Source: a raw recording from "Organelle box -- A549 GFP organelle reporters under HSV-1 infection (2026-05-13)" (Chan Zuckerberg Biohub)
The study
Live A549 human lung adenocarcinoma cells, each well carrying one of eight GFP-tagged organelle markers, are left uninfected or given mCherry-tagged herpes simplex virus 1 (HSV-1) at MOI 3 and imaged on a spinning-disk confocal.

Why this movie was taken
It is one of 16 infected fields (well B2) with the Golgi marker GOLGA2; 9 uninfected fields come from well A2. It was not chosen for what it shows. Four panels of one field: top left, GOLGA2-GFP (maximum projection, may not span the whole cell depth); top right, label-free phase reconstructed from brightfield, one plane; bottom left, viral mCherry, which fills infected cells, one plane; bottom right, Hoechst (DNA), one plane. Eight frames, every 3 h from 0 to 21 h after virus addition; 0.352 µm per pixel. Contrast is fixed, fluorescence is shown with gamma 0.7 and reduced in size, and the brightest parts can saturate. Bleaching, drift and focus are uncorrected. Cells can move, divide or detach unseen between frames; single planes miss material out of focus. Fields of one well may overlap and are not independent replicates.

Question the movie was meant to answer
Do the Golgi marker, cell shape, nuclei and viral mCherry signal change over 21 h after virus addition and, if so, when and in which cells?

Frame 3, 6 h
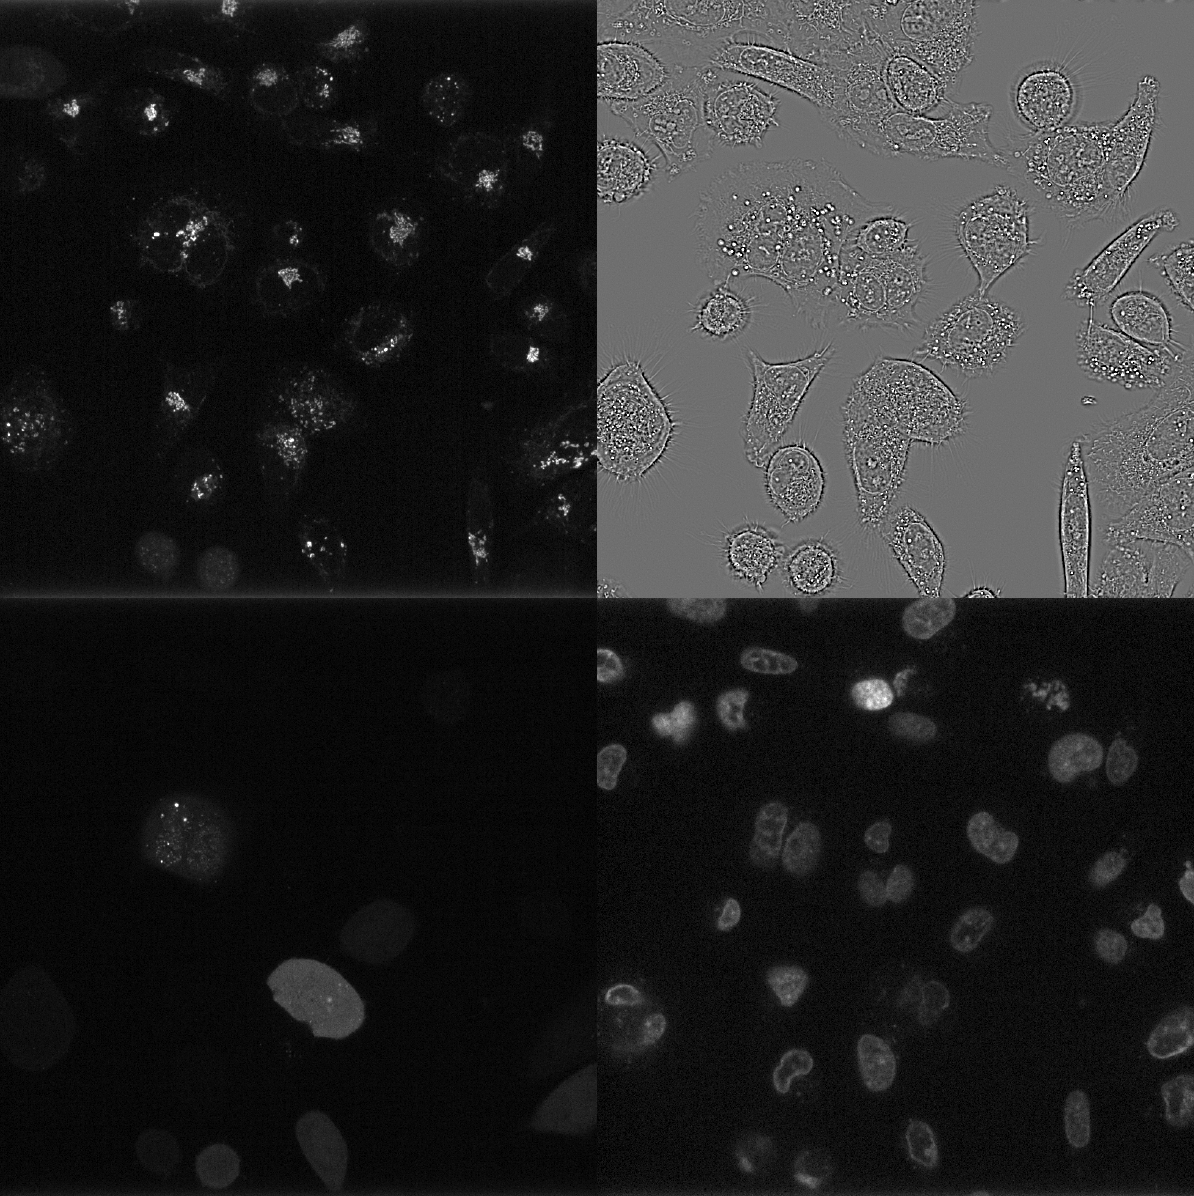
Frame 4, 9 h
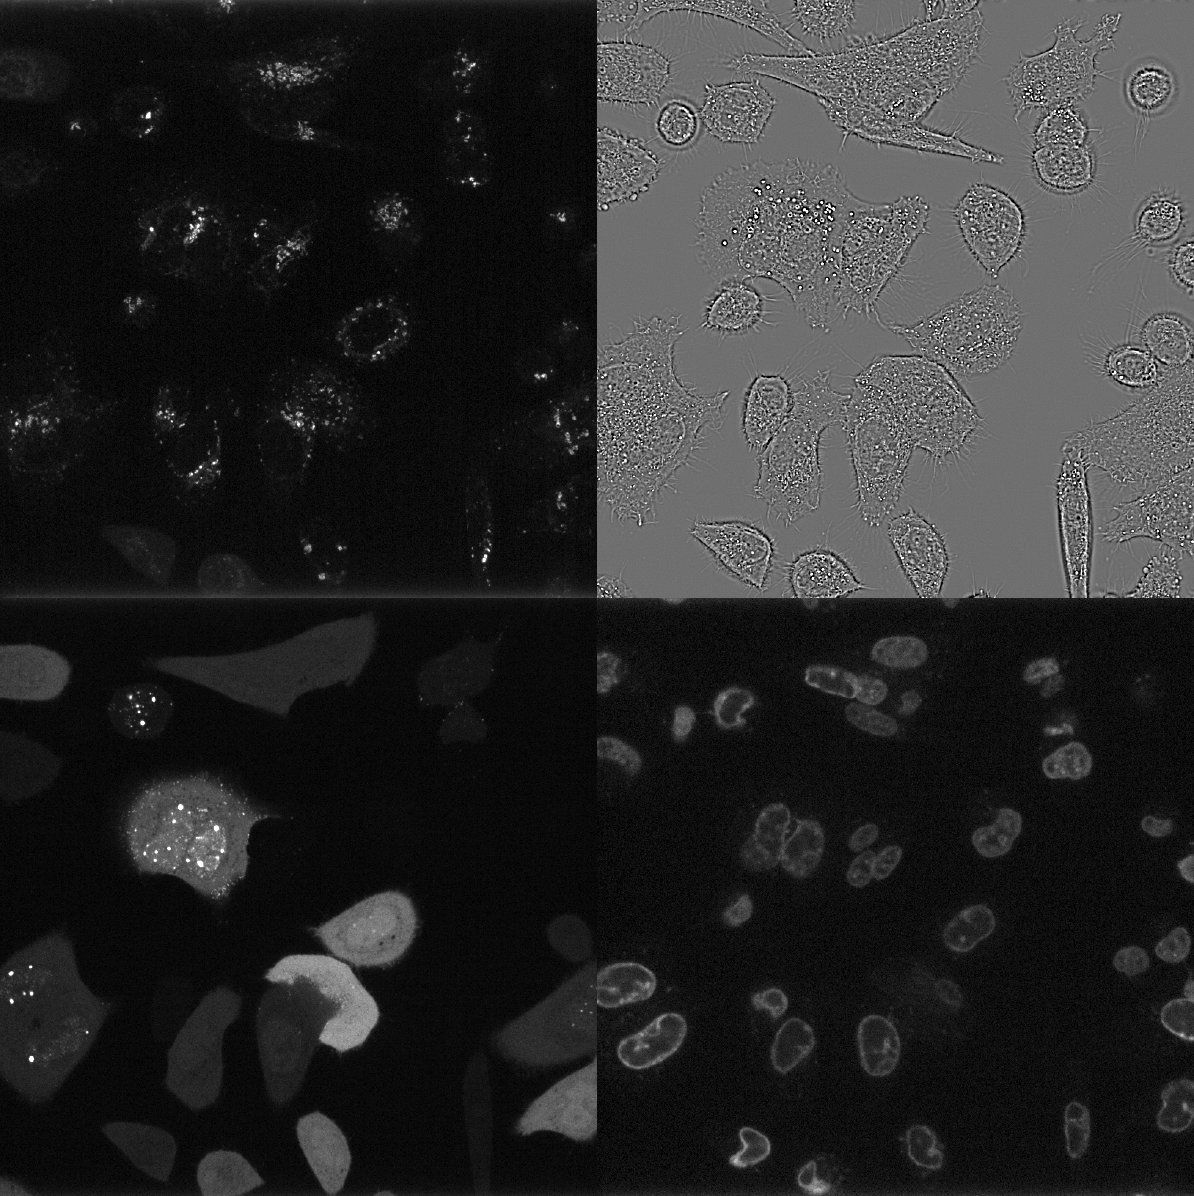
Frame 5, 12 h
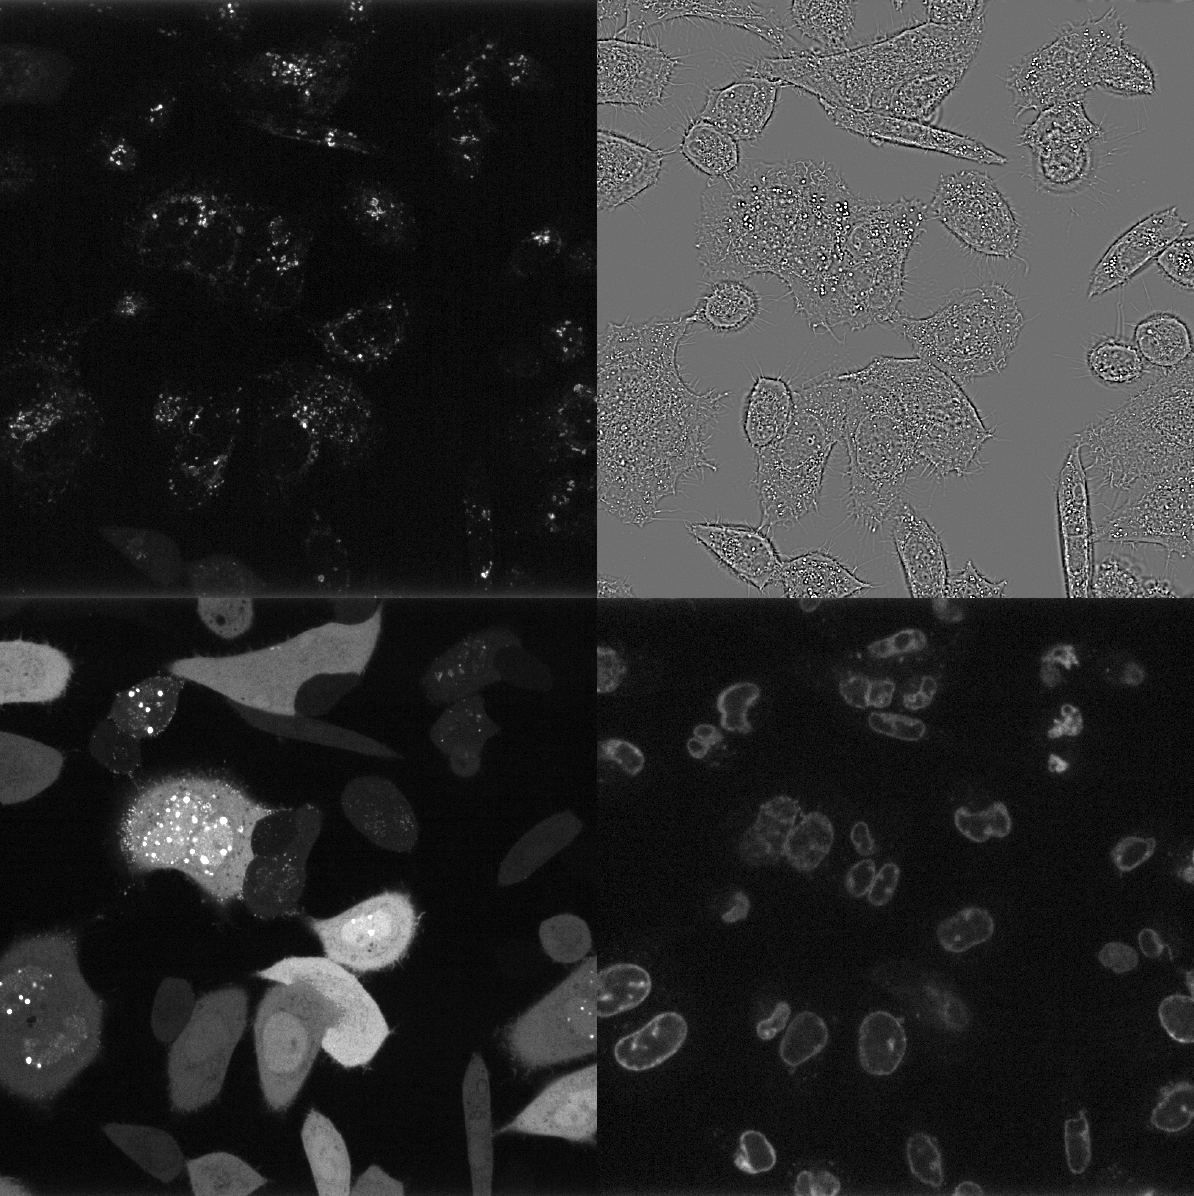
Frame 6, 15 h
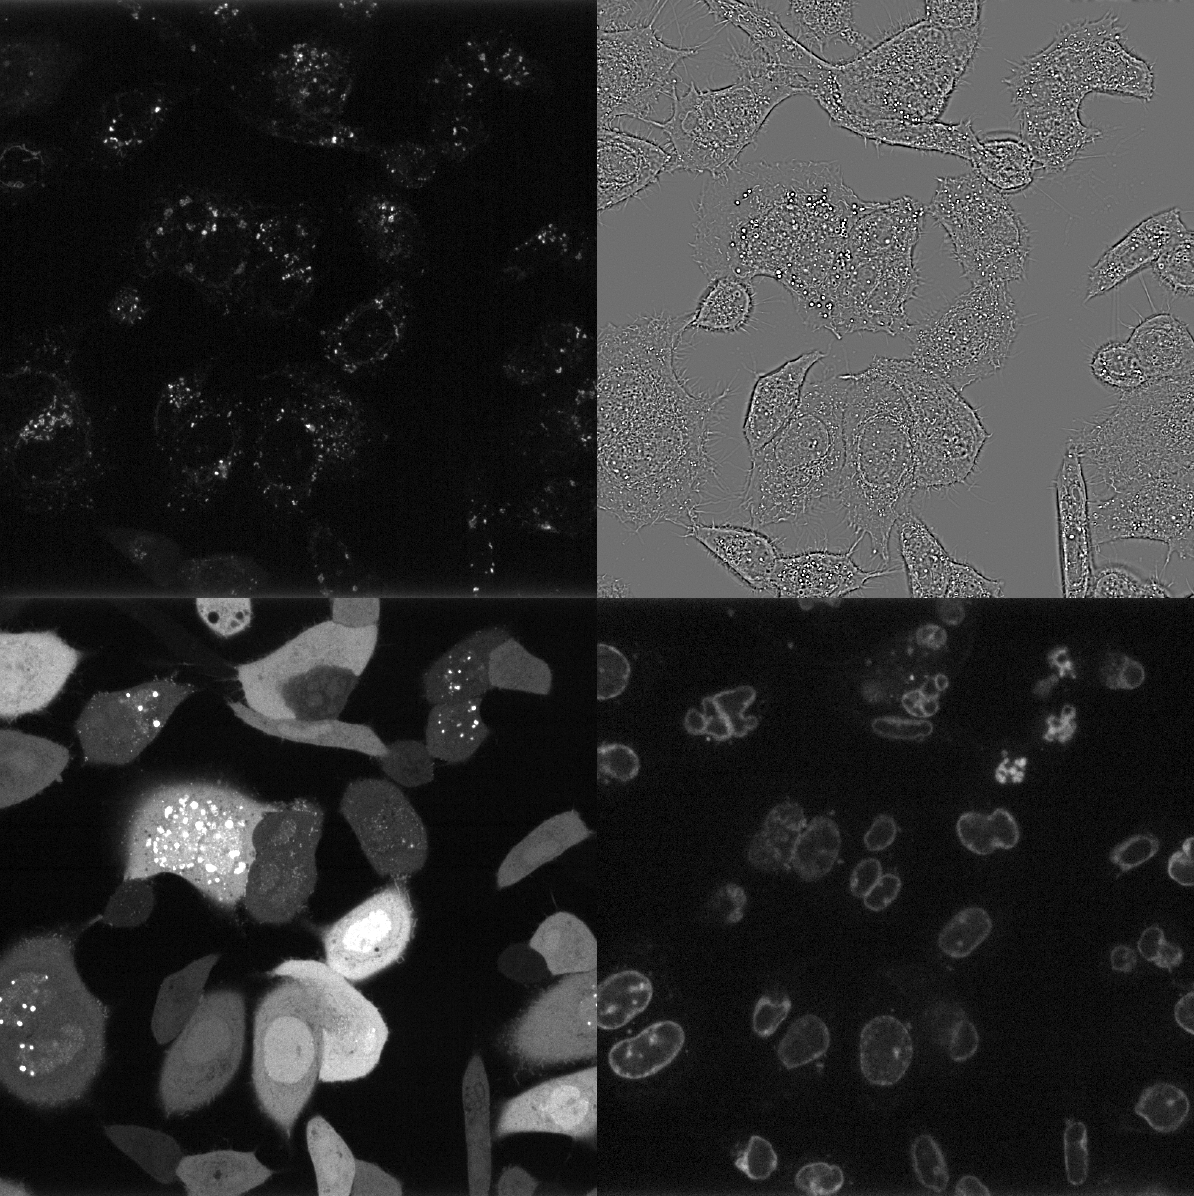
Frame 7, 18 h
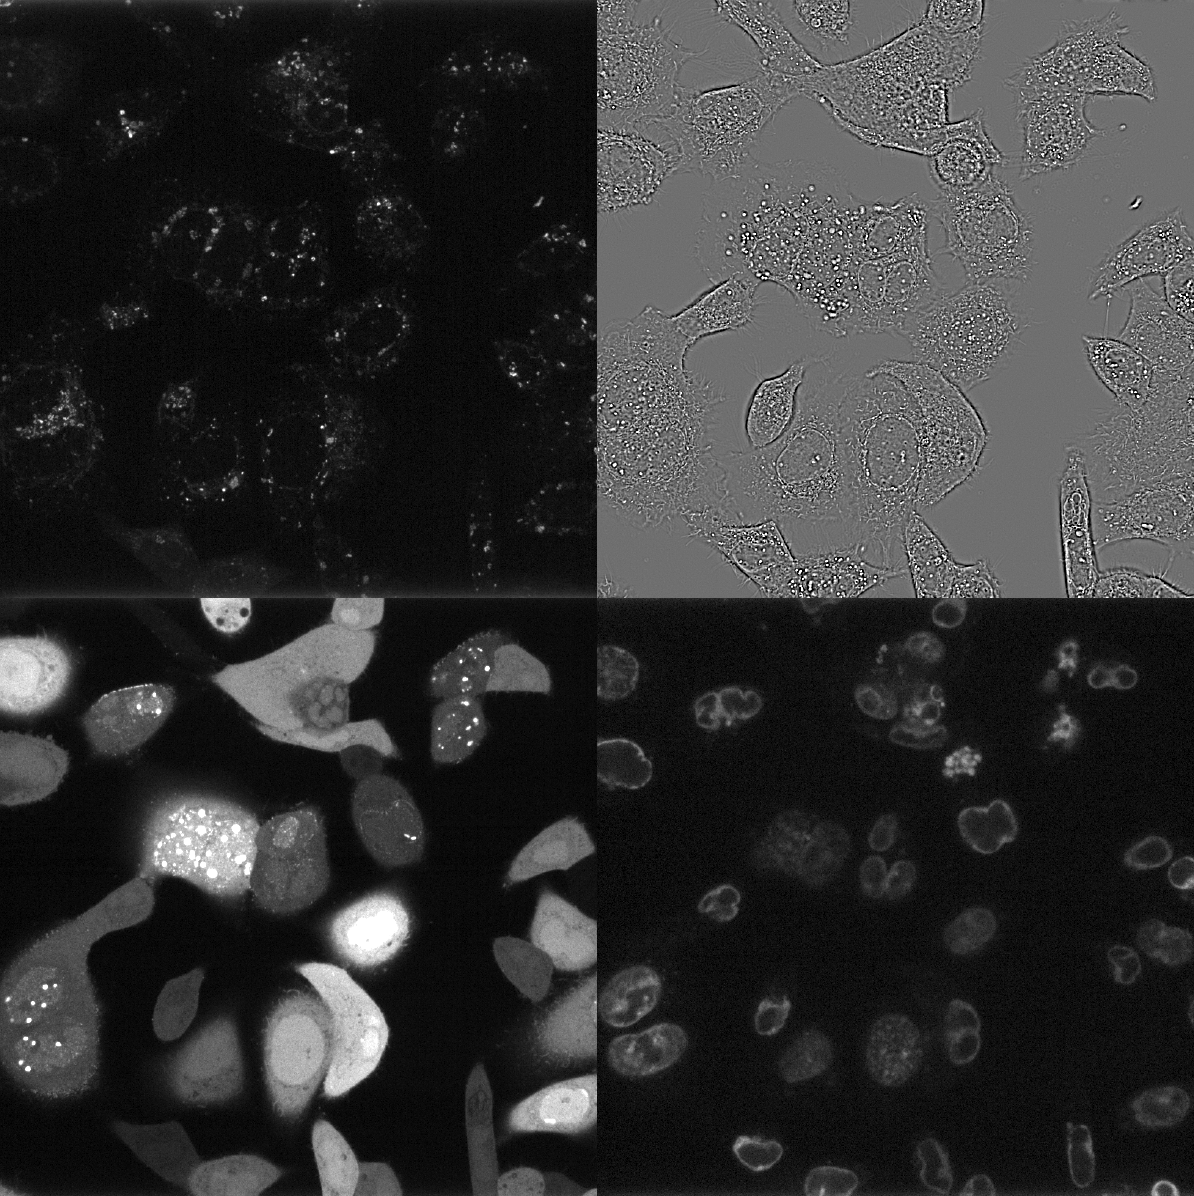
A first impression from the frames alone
Focal versus diffuse mCherry is set at onset and does not follow brightness or time since onset. Seen: at 6 h the central binucleate cell already has bright mCherry foci over a faint body, while the brighter, earlier-positive crescent cell is nearly uniform. At 21 h the dim upper right pair and the left binucleate cell still have discrete foci, and the bright crescent and long upper cells mostly lack them. Dose or age alone would not predict this. Most focal cells have two nuclei or lobed and clumped DNA. The crescent cell also has two nuclei, so this association is loose. Inference: the cell's state at entry (ploidy, cell cycle, innate response) may steer the virus into a different replication or assembly route. Viral protein aggregation in stressed polyploid cells is an alternative.

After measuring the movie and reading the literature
Viral red spots persist, but not fixed early
In herpes-infected lung cells the red viral signal forms bright spots in some cells and is smooth in others; nuclei spotted when the signal first appears are more often spotted hours later, but the pattern is not fixed, because spots can be gained or lost, and cells with two nuclei are no more likely to have them.

What speaks against the reader comes first. The pattern is not fixed at onset: 2/25, 9/24 and 2/20 nuclei spotted at first detection score smooth 3, 6 and 9 h later, and 9/59, 9/49 and 8/41 smooth ones score spotted. By an absolute rule 24 of 53 smooth nuclei are spotted at 6 h. Some of this switching may be the single imaged plane or linking error. Independence from brightness holds only for relative spot count; absolute count rises with it (rho 0.30-0.42).

The central contrast fails. The bright crescent cell, the reader's smooth example, has spots near its nuclei at 6 h that pass the same rule. Its nuclei then lie out of plane, and implanted weak spots are recovered 92% of the time at 6 h but 28% at 21 h. The link to two nuclei fails too: 25/71 multinucleate against 27/70 single nuclei are spotted at 12 h, and nuclear area, shape and summed Hoechst before infection do not differ. Nuclei larger when scored do carry more spots, perhaps as a result of infection.

What is seen: the spots are real. One uninfected field has none in 329 measured nuclei, and GFP is not raised under them. Mixed cells recur in all four infected fields opened, all from one well. Many spots lie over nuclei early, but by 18-21 h the excess is small or absent. Over 105 nuclei tracked through onset, spotted nuclei are more often spotted later: 23/25 vs 9/59 after 3 h, 15/24 vs 9/49 after 6 h and 18/20 vs 8/41 after 9 h. This survives stratifying by movie and onset frame, or by onset brightness and area (to 9 h), merging likely sister nuclei, and dropping the main movie, which is unusually rich in focal onsets.

What is untested: the cause. The record does not name the tagged protein, and no capsid, chaperone, cell-cycle or innate marker exists here. The best inference is that a viral fusion protein condenses at variable times, as capsid assemblies or aggregates. Contrast at onset is a continuum, not two clear classes. The nearest paper opened, PMC3432071, reports such mixtures for tagged VP26, with aggregates in 25% of nuclei at 6 h and 70% by 10 h. Left as new is only the persistence from first detection, in one well; genome number or stock variants could explain it. Z-stacks and the tag's identity would settle most of it.

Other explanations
(a) Single-plane sampling and masking by bright fill: contributes in part about 80%, whole account about 15%. For: crescent nuclei out of plane, lower recovery in bright bodies; it could also produce the dip at +6 h (15/24) before 18/20 at +9 h. Against: Hoechst sharpness does not predict spot count (partial rho -0.12 to 0.07), and a persistent signal within brightness strata.
(b) Cell state at entry chooses a route (ploidy, cell cycle, innate response): about 8%. For: persistence; current nuclear area correlates with absolute spot count (rho 0.33-0.45 at 9-21 h; partial 0.32-0.42 given brightness and sharpness), though infection may enlarge nuclei. Against: pre-infection area, shape, summed Hoechst and multinucleation are null; sister nuclei were discordant in 12 of 45 apparent pairs at 12 h (automated pairing). Cell cycle and innate response were not measured.
(c) Number of initiating genomes, or a stock mixing fusion and free-tag virus: about 10%; untestable here.
(d) Aggregation in stressed polyploid cells: aggregation plausible, polyploid part not supported.
(e) Noise or bleed-through: under 2%.

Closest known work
Nearest: PMC3432071 (opened in passages), tagged-VP26 HSV-1. Same: mixed nuclei, none / single capsids / grainy / aggregates, with aggregates commoner over time (25% of nuclei at 6 h, 70% by 10 h for one GFP-VP26 strain), depending on tag and cell type. Differs: identified protein, quantified from images classified by time point rather than cells followed from onset in the passages read, other cell types in the passages read. Left as new: only that state at first detection predicts later state, with switching, in one well.
PMC5676043 (opened in passages): live single-cell HSV-1; cell-cycle state predicts whether expression starts. Differs: expression success and host-protein foci.
PMC7948757 (opened in passages): ICP0/gC-mCherry stage reporter, large cell variation. Differs: known proteins, gC juxtanuclear.
PMC12204162 (opened in passages): HSV-1 VICE nuclear aggregates with HSC70 and nascent proteins. Differs: host markers, fibroblasts.
PMC2752995, PMC5161387, PMC3116869: abstracts only, not opened.

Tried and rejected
First detector fired on cell edges, replaced by a ring-percentile one. One script returned nothing and was rerun with crops. Null: Hoechst sharpness, pre-infection nuclear features, GFP bleed-through, multinucleation also within small and large nuclei, clear two-class onset. Not found: Hoechst exclusion at foci. Could the data form have produced it? mCherry is one plane, not a projection, so missed planes can create false diffuse cells and false switching; gamma was inverted before measuring, size reduction can lose small spots, and saturation hides foci in bright cells (body >0.6 excluded). None would create foci absent from the control. Frames 3 h apart and automatic linking make errors and lose tracks (38/105 by +9 h). Lobed nuclei are over- or under-split. The sister merge used the first available value of each group, so merged counts are approximate. My first draft omitted the +6 h result and gave the wrong track number for persistence; both are corrected.

